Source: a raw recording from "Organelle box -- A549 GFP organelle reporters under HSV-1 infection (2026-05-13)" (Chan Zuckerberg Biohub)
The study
Live A549 human lung adenocarcinoma cells, each well carrying one GFP-tagged organelle marker, are imaged uninfected or after adding mCherry-tagged herpes simplex virus 1 (HSV-1) at MOI 3. The collection pairs organelle, label-free, virus and DNA images over time.

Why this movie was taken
It is one of 16 infected fields from well B3 for the LAMP1 marker; uninfected control fields come from well A3. Nobody chose it for what it shows. Four panels show one field: top left, GFP-LAMP1 (lysosome marker), a maximum projection that may not span the cells' whole depth; top right, label-free phase, one plane; bottom left, the virus's mCherry, which fills infected cells, one plane; bottom right, Hoechst (DNA), one plane. Spinning-disk confocal, 0.352 µm per pixel. Eight frames, at 0, 3, 6, 9, 12, 15, 18 and 21 h after virus was added; cells can move, divide or detach unseen between them. Fluorescence has fixed contrast and gamma 0.7, and the brightest parts can saturate. Bleaching, drift and focus are uncorrected. Fields of one well may overlap and are not independent replicates.

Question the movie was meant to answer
Do LAMP1 signal, cell shape, nuclei and viral mCherry change over 21 h after virus is added, and if so when and in which cells?

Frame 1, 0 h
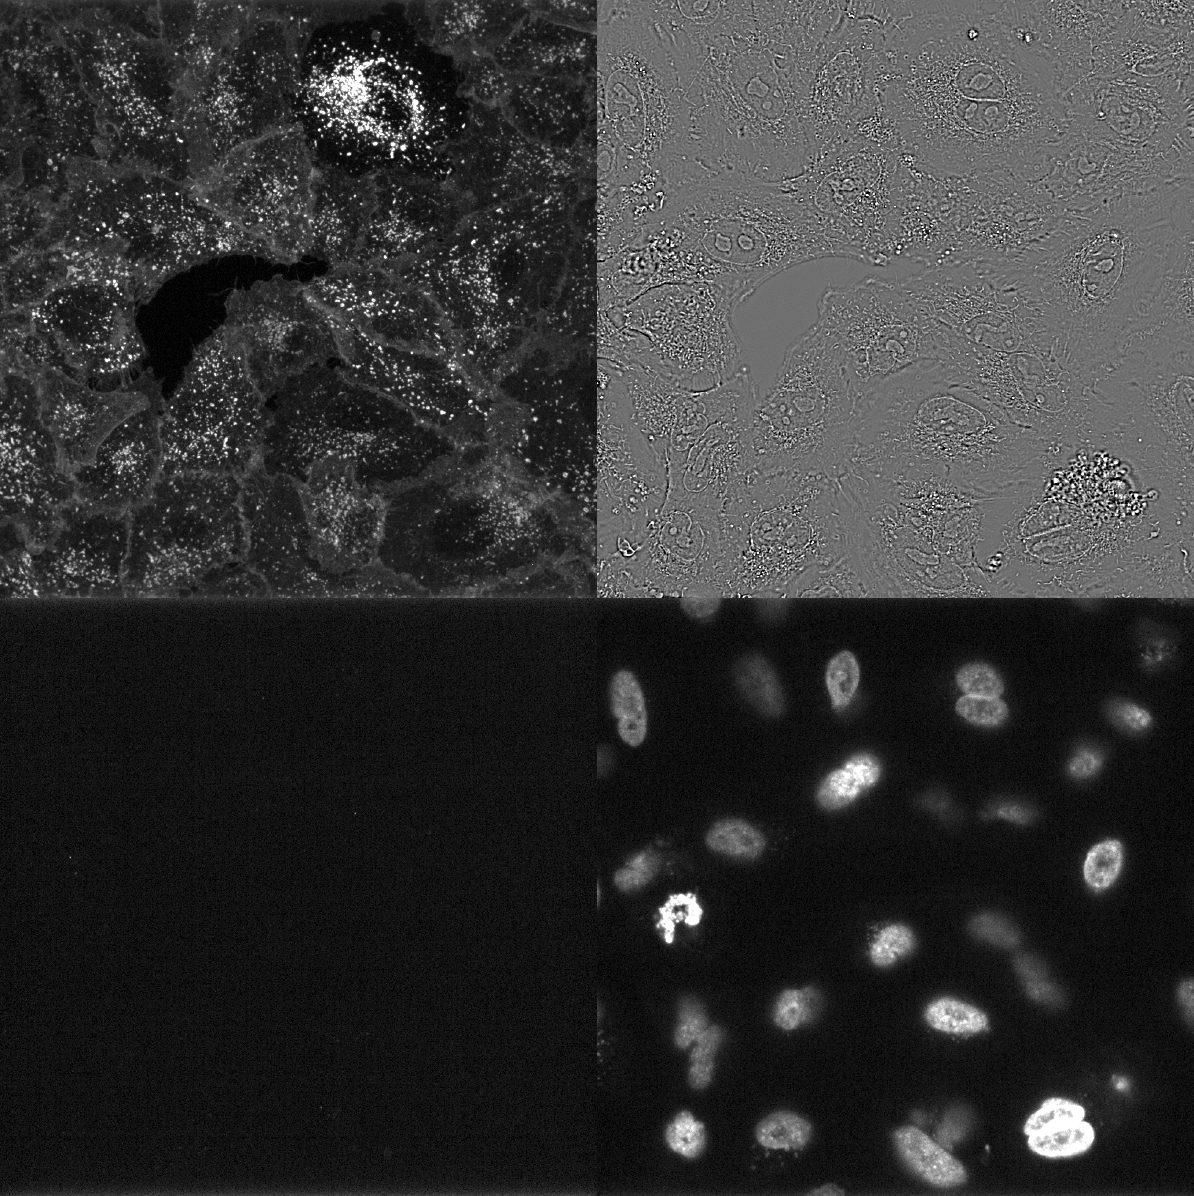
These A549 cells form a nearly confluent epithelial sheet, and each carries GFP-LAMP1, a glycoprotein of late endosome and lysosome membranes. Lysosomes normally receive cargo from endocytosis and autophagy, and microtubule motors move them between the nucleus and the periphery. HSV-1 is known to deliver its genome to the nucleus, replicate in compartments that push host chromatin aside, and acquire its final envelope from cytoplasmic membranes. The experiment asks how lysosomes, cell shape and nuclei change as viral mCherry appears. At MOI 3, random delivery would put at least one infectious unit in about 95% of cells, though not synchronously.

At 0 h the cells show no sign of viral expression: mCherry is at background, as expected before viral genes are expressed. They are flat and spread around one open gap, with LAMP1 in discrete puncta, often clustered near nuclei, and faintly along cell borders, suggesting some reaches the plasma membrane. One binucleate cell has far brighter lysosomes but a dark periphery, so reporter level and distribution already vary. Another cell's chromatin is condensed into a ring with lysosomes around it, probably prometaphase. A very bright nuclear pair lies beside a granular, possibly dying mass. These differences precede any viral effect.

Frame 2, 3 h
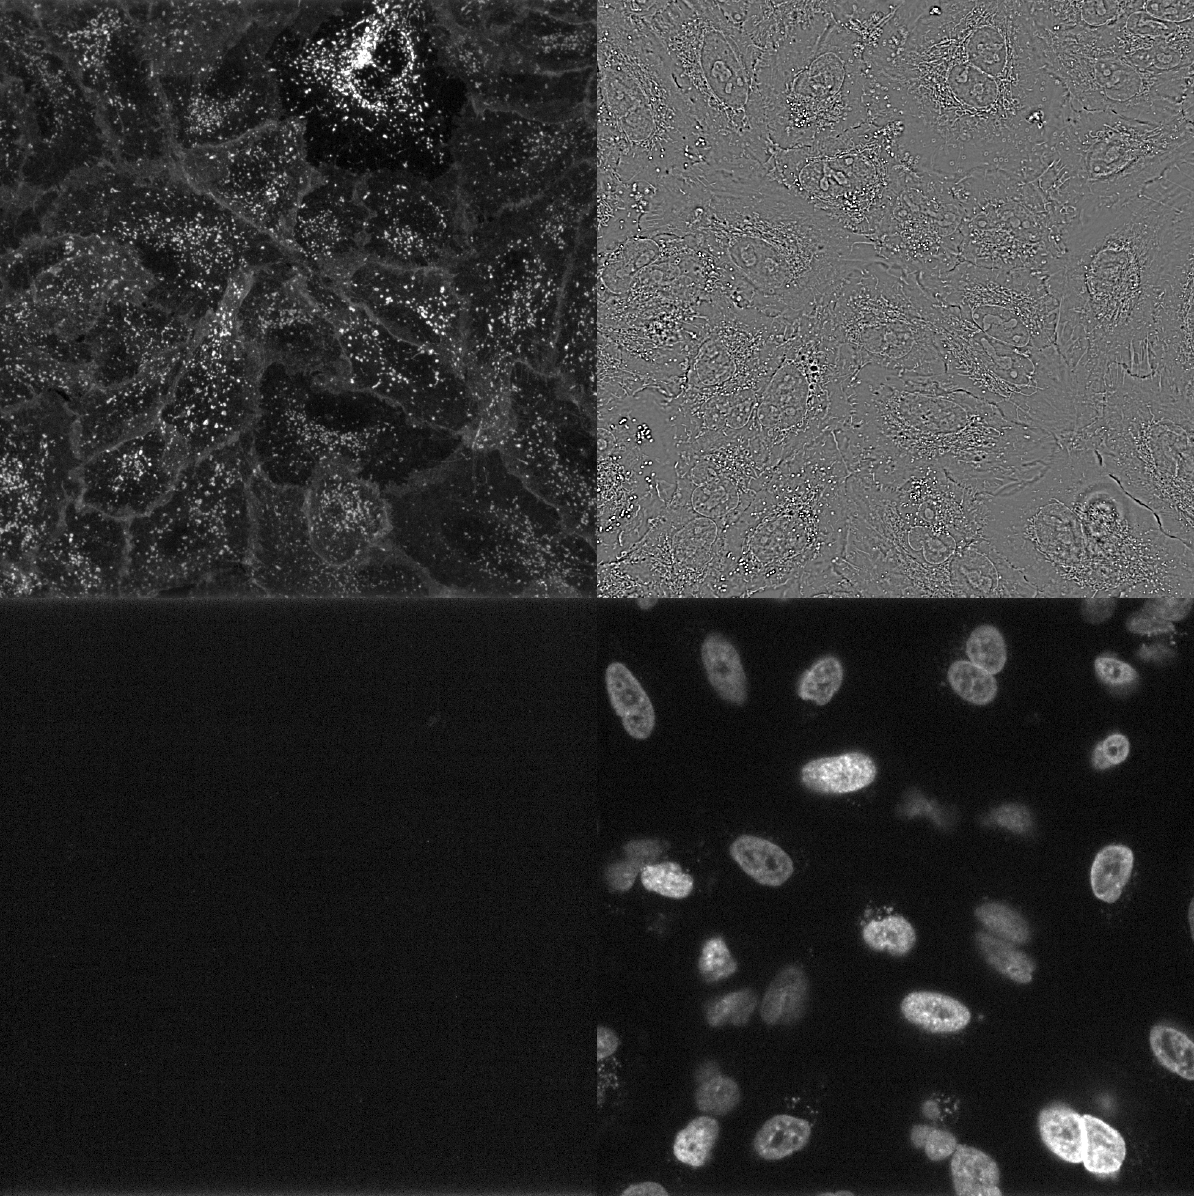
The sheet still behaves like healthy, growing epithelium: over these 3 h its cells have spread and migrated into the open gap until their LAMP1-lined borders meet where it was. Such closure is probably driven by actin-based protrusion. One cell has also apparently finished mitosis, because the condensed chromatin ring is gone and two compact, bright interphase nuclei flank its former site; they are probably its daughters, though the division itself was not captured.

Viral mCherry remains at background. That does not mean the cells are uninfected: HSV-1 can enter and begin early transcription within this time, while visible mCherry needs expression and maturation. Lysosomes remain discrete puncta without a consistent field-wide shift, and the strongly labelled binucleate cell keeps its perinuclear cluster. Most nuclei retain normal texture and appear sharper, probably from focus. The very bright nuclear pair is dimmer but intact, and most of the granular mass beside it has gone, so the mass was probably a separate dying cell or debris.

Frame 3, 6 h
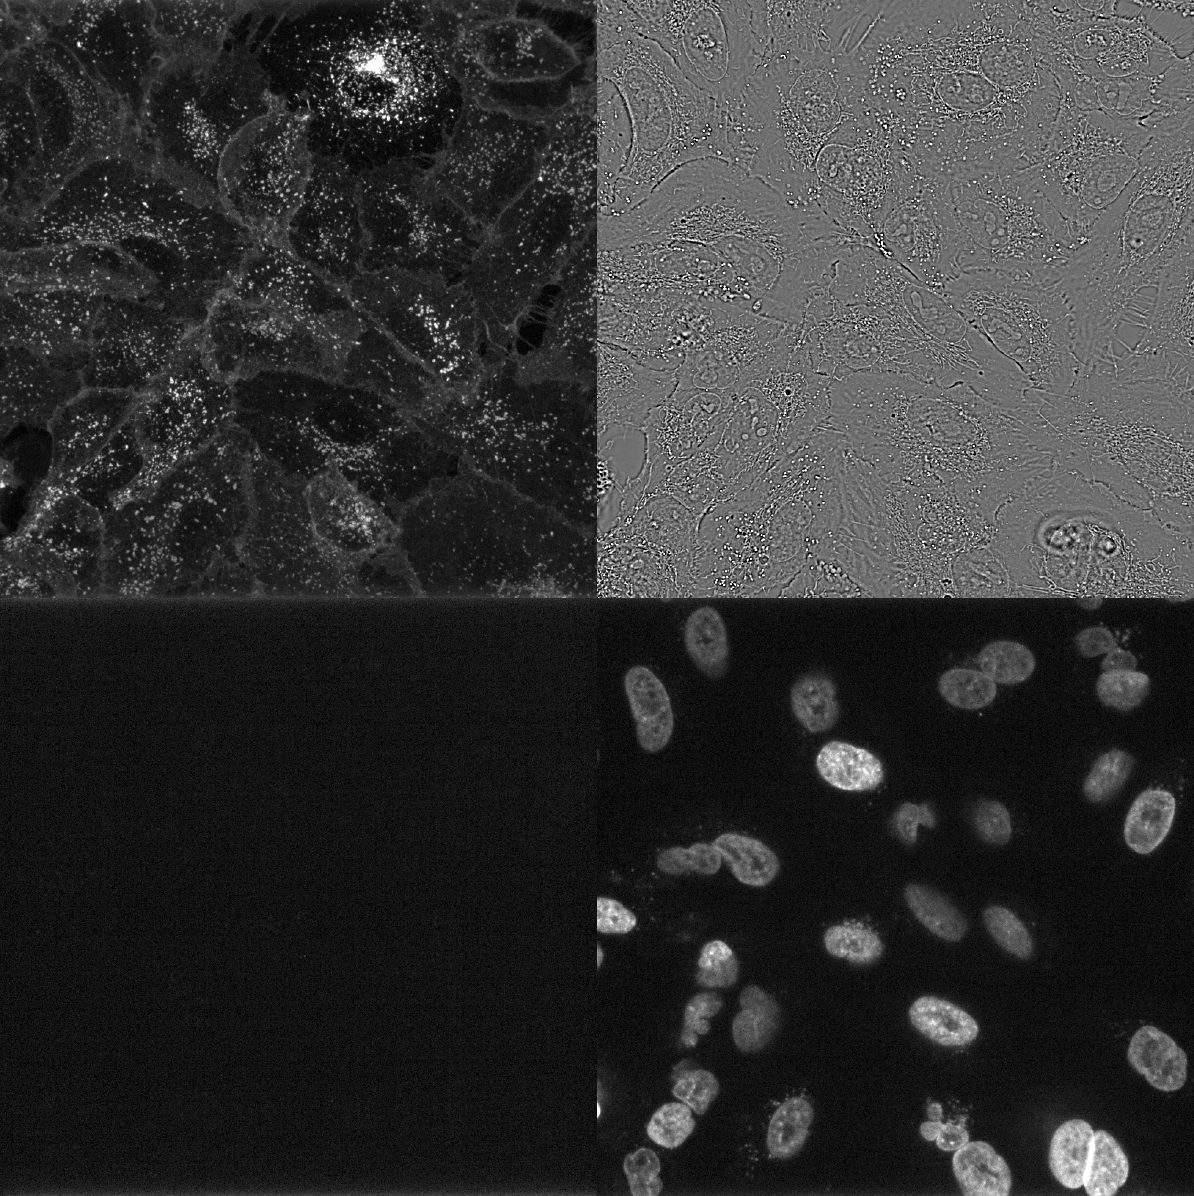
The cells remain motile and attached, still with no detectable viral expression: mCherry stays at background in every cell. Known HSV-1 timing allows early genes and even genome replication by 6 h, so infection may be under way unseen, with the reporter lagging. Nuclei do not show it either; most keep textured chromatin, and the lobed or notched ones occur without mCherry.

The sheet is rearranging rather than simply sealing. Two nuclei that were pressed together have moved apart, and small gaps have opened at a few borders, one crossed by thin LAMP1-lined strands that are probably retraction fibres. Ordinary migration could do this; early viral loosening of adhesion cannot be excluded without the control.

The strongly labelled binucleate cell has gathered lysosomes into a tighter spot beside its nuclei, probably by dynein-driven transport toward the centrosome. Its neighbours show no consistent shift, so this is not yet a virus-linked response.

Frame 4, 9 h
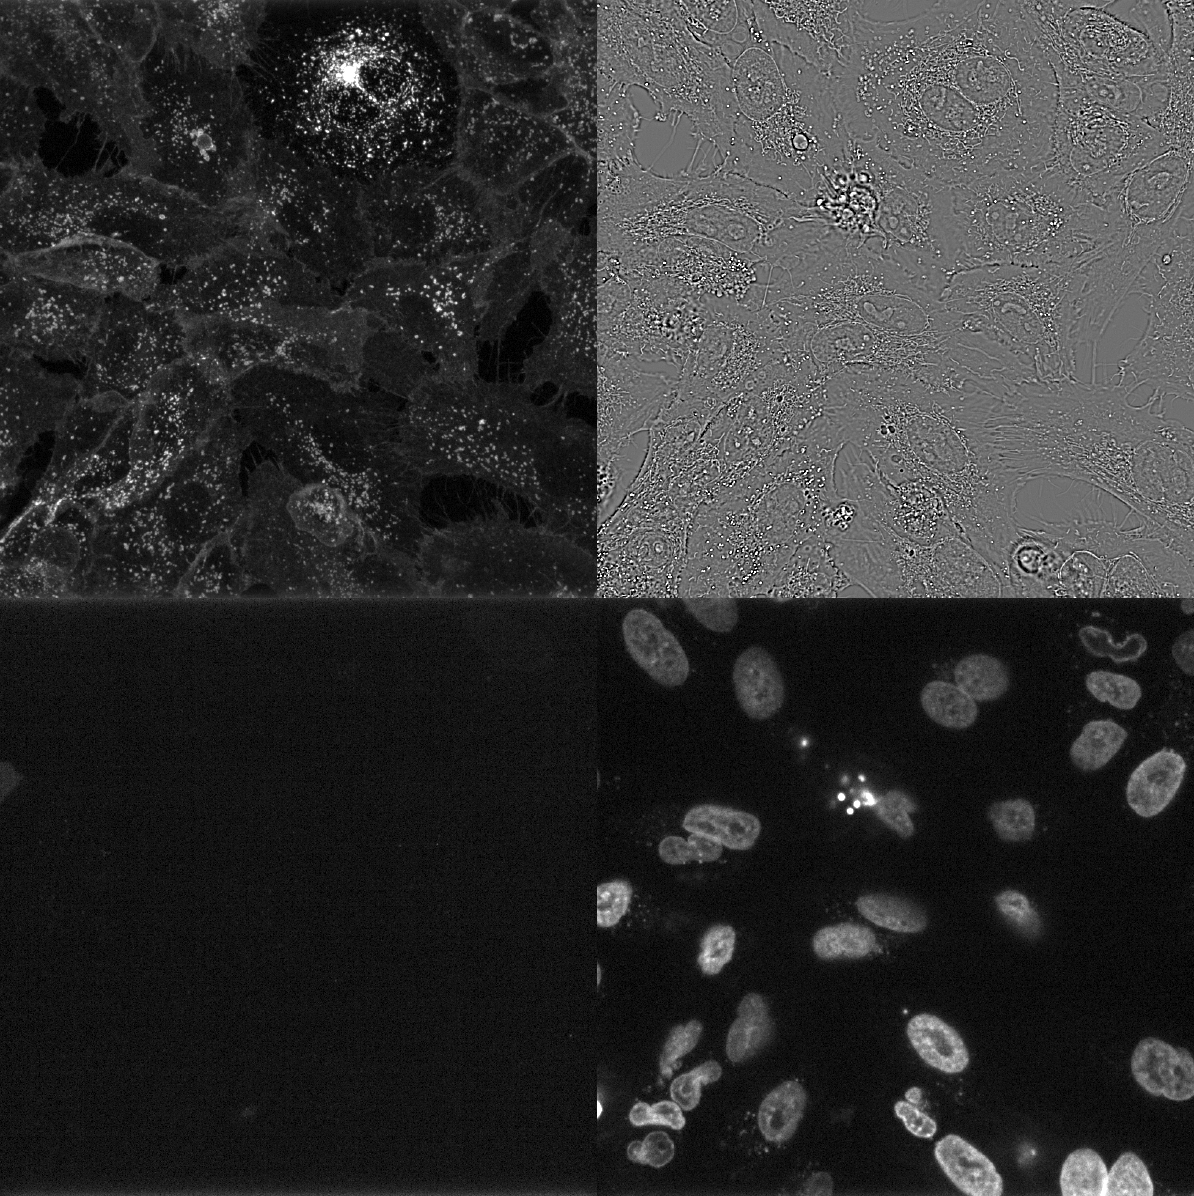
The first viral expression appears, in two cells. mCherry rises in one cell cut off by the left field edge, and much more weakly in a whole cell near the upper right, beside the strongly LAMP1-labelled binucleate cell. In that second area one nucleus has become hollow, its chromatin pressed into a thin, kidney-shaped rim. Expanding HSV-1 replication compartments are known to push host chromatin to the nuclear edge in this way [PMC6832731], so mCherry and nuclear change here support each other. Nearly all other cells remain at background; a faint patch near the lower border overlies granular debris and could be autofluorescence.

Another cell has died, probably by apoptosis: its bright, intact nucleus is replaced by compact DNA beads within a blebbed mass. It lacks mCherry, so a viral cause is unproven. A separate DNA bead sits inside a round LAMP1-lined body in a neighbour, perhaps a fragment engulfed into a phagolysosome.

Gaps have reopened, to about 2% of the field, spanned by retraction fibres, so cells are losing contact or contracting. Uninfected fields, which began with more open space, have mostly been filling theirs. The binucleate cell keeps its tight lysosome cluster, and lysosomes show no shared shift.

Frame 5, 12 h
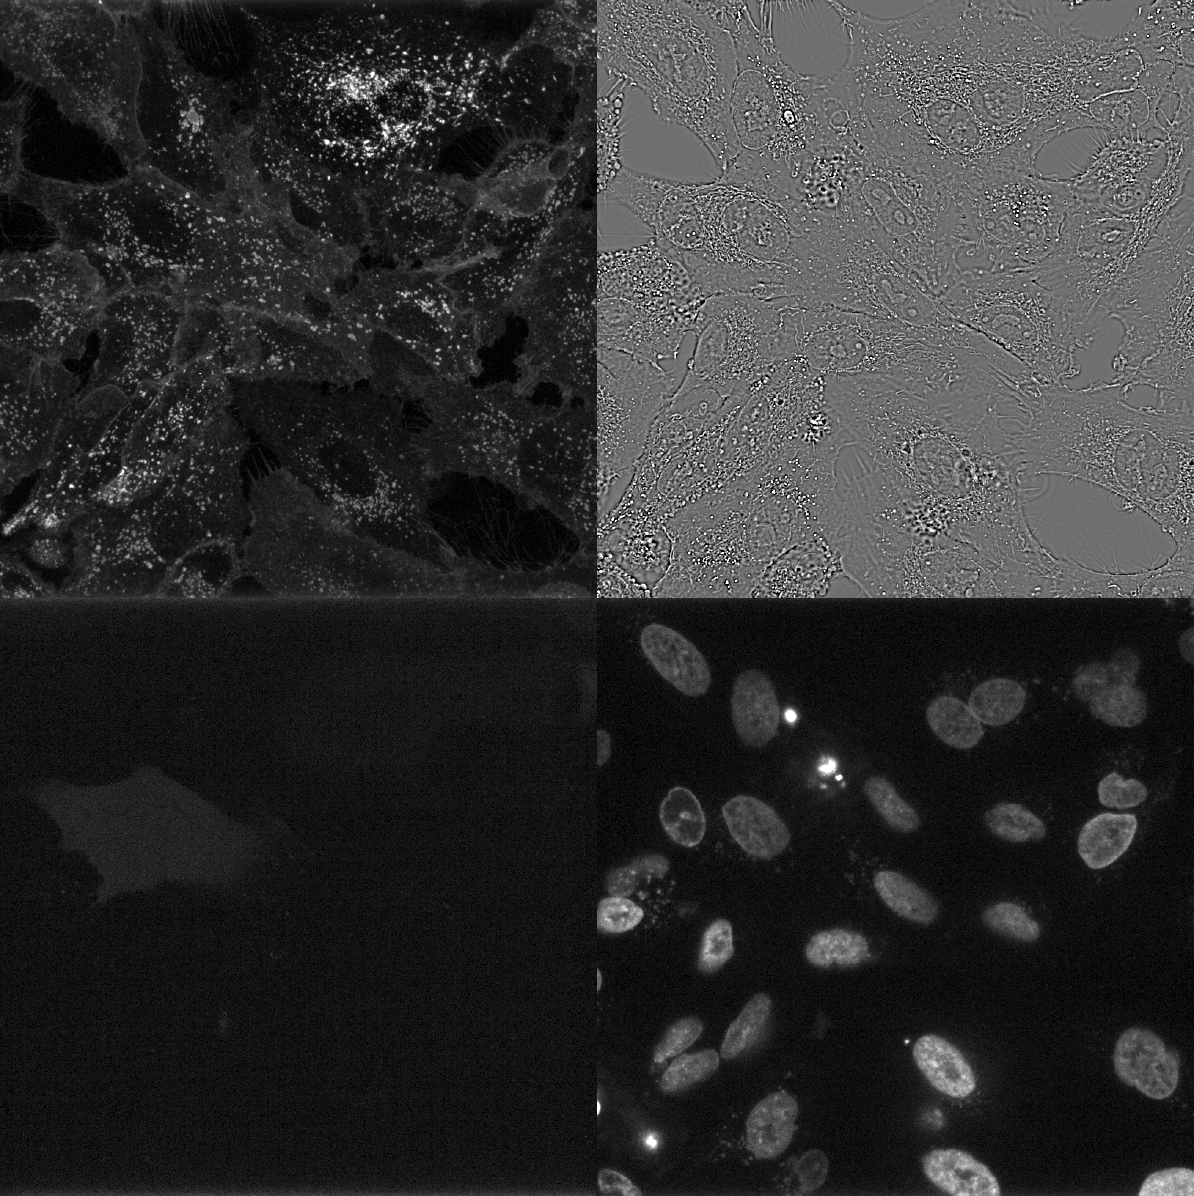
Infected cells now appear to be fusing with neighbours. The strongly LAMP1-labelled binucleate cell has lost its border with the upper-right neighbours, one of which expressed mCherry at 9 h: its bright lysosomes spill into their territory, and one very faint, even mCherry level covers both. Cell fusion, which some HSV-1 glycoprotein variants cause extensively [PMC2453120], would explain this shared content; overlap is less likely. The neighbours' nuclei are now blurred, so the hollow one cannot be picked out. The tight lysosome cluster has loosened, perhaps as the two cytoplasms merge.

A clearer host left of centre is about three times brighter, with mCherry out to its tapered ends. Two nuclei lie within it: one textured, and one not seen there at 9 h, with its DNA pressed into a thin rim around a dark interior and a small central focus. The mCherry cell at the left edge is gone, so it may have moved in or fused with the resident cell; overlap remains possible. The host's LAMP1 puncta stay scattered. mCherry also enters at the upper-right edge.

At lower left, two lobed nuclei have given way to a compact DNA bead in a granular, rounded mass, probably another death, without mCherry. The engulfed-looking DNA body is brighter and still LAMP1-lined, supporting phagocytosis. Gaps now cover about 6% of the field.

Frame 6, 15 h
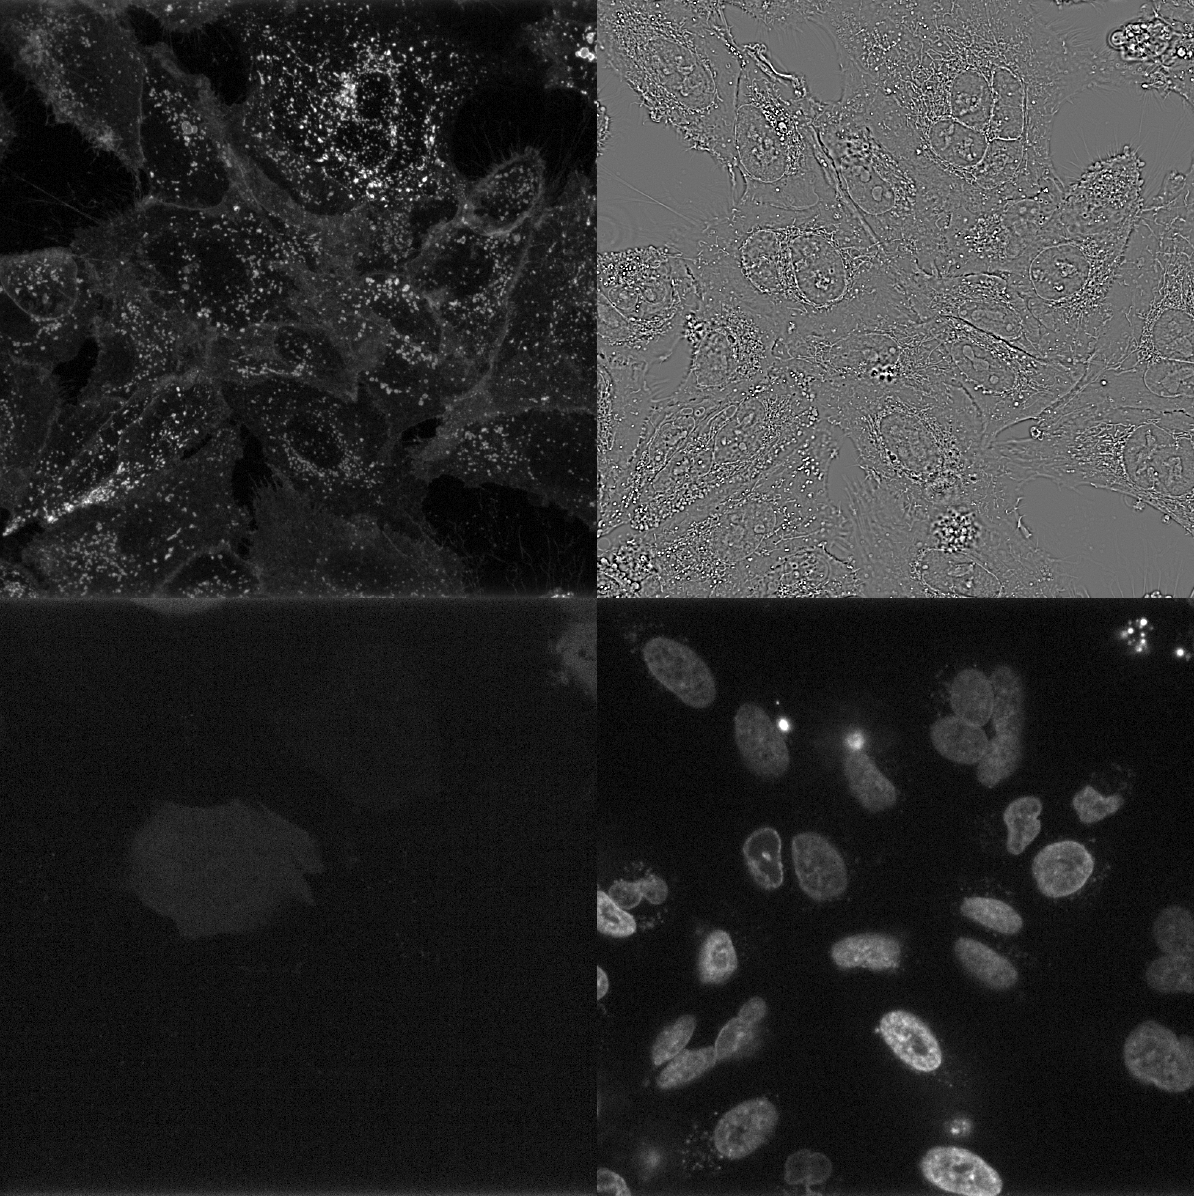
Nuclei gather inside the probable fused cell: two further, blurrier nuclei now abut the pair of the strongly LAMP1-labelled cell, and all lie within one faint mCherry outline. Nuclei drawn together in a shared cytoplasm are typical of a syncytium, so the nuclear movement strengthens fusion over overlap. Its lysosomes are scattered more widely and its mCherry has not risen, as expected if reporter was diluted from a neighbour; mCherry here need not mean that each nucleus is infected.

The brighter host is still alive and motile: it has drawn in its tapered ends and moved toward the field centre, with mCherry little brighter than at 12 h. Its hollow nucleus and more normal neighbour moved with it, which favours one binucleate cell. The hollow nucleus keeps its DNA rim and inner focus but is now notched. If viral replication emptied it, the nuclei sharing this cytoplasm are probably at different stages. LAMP1 puncta remain scattered around both.

mCherry strengthens at the upper-right edge, beside a blebbed mass with beaded DNA that is probably apoptotic, and another positive cell reaches in at the top. Open space has doubled to about 11% of the field, with the upper-left and upper-right gaps growing most, so the sheet is losing cover overall although some smaller gaps have closed.

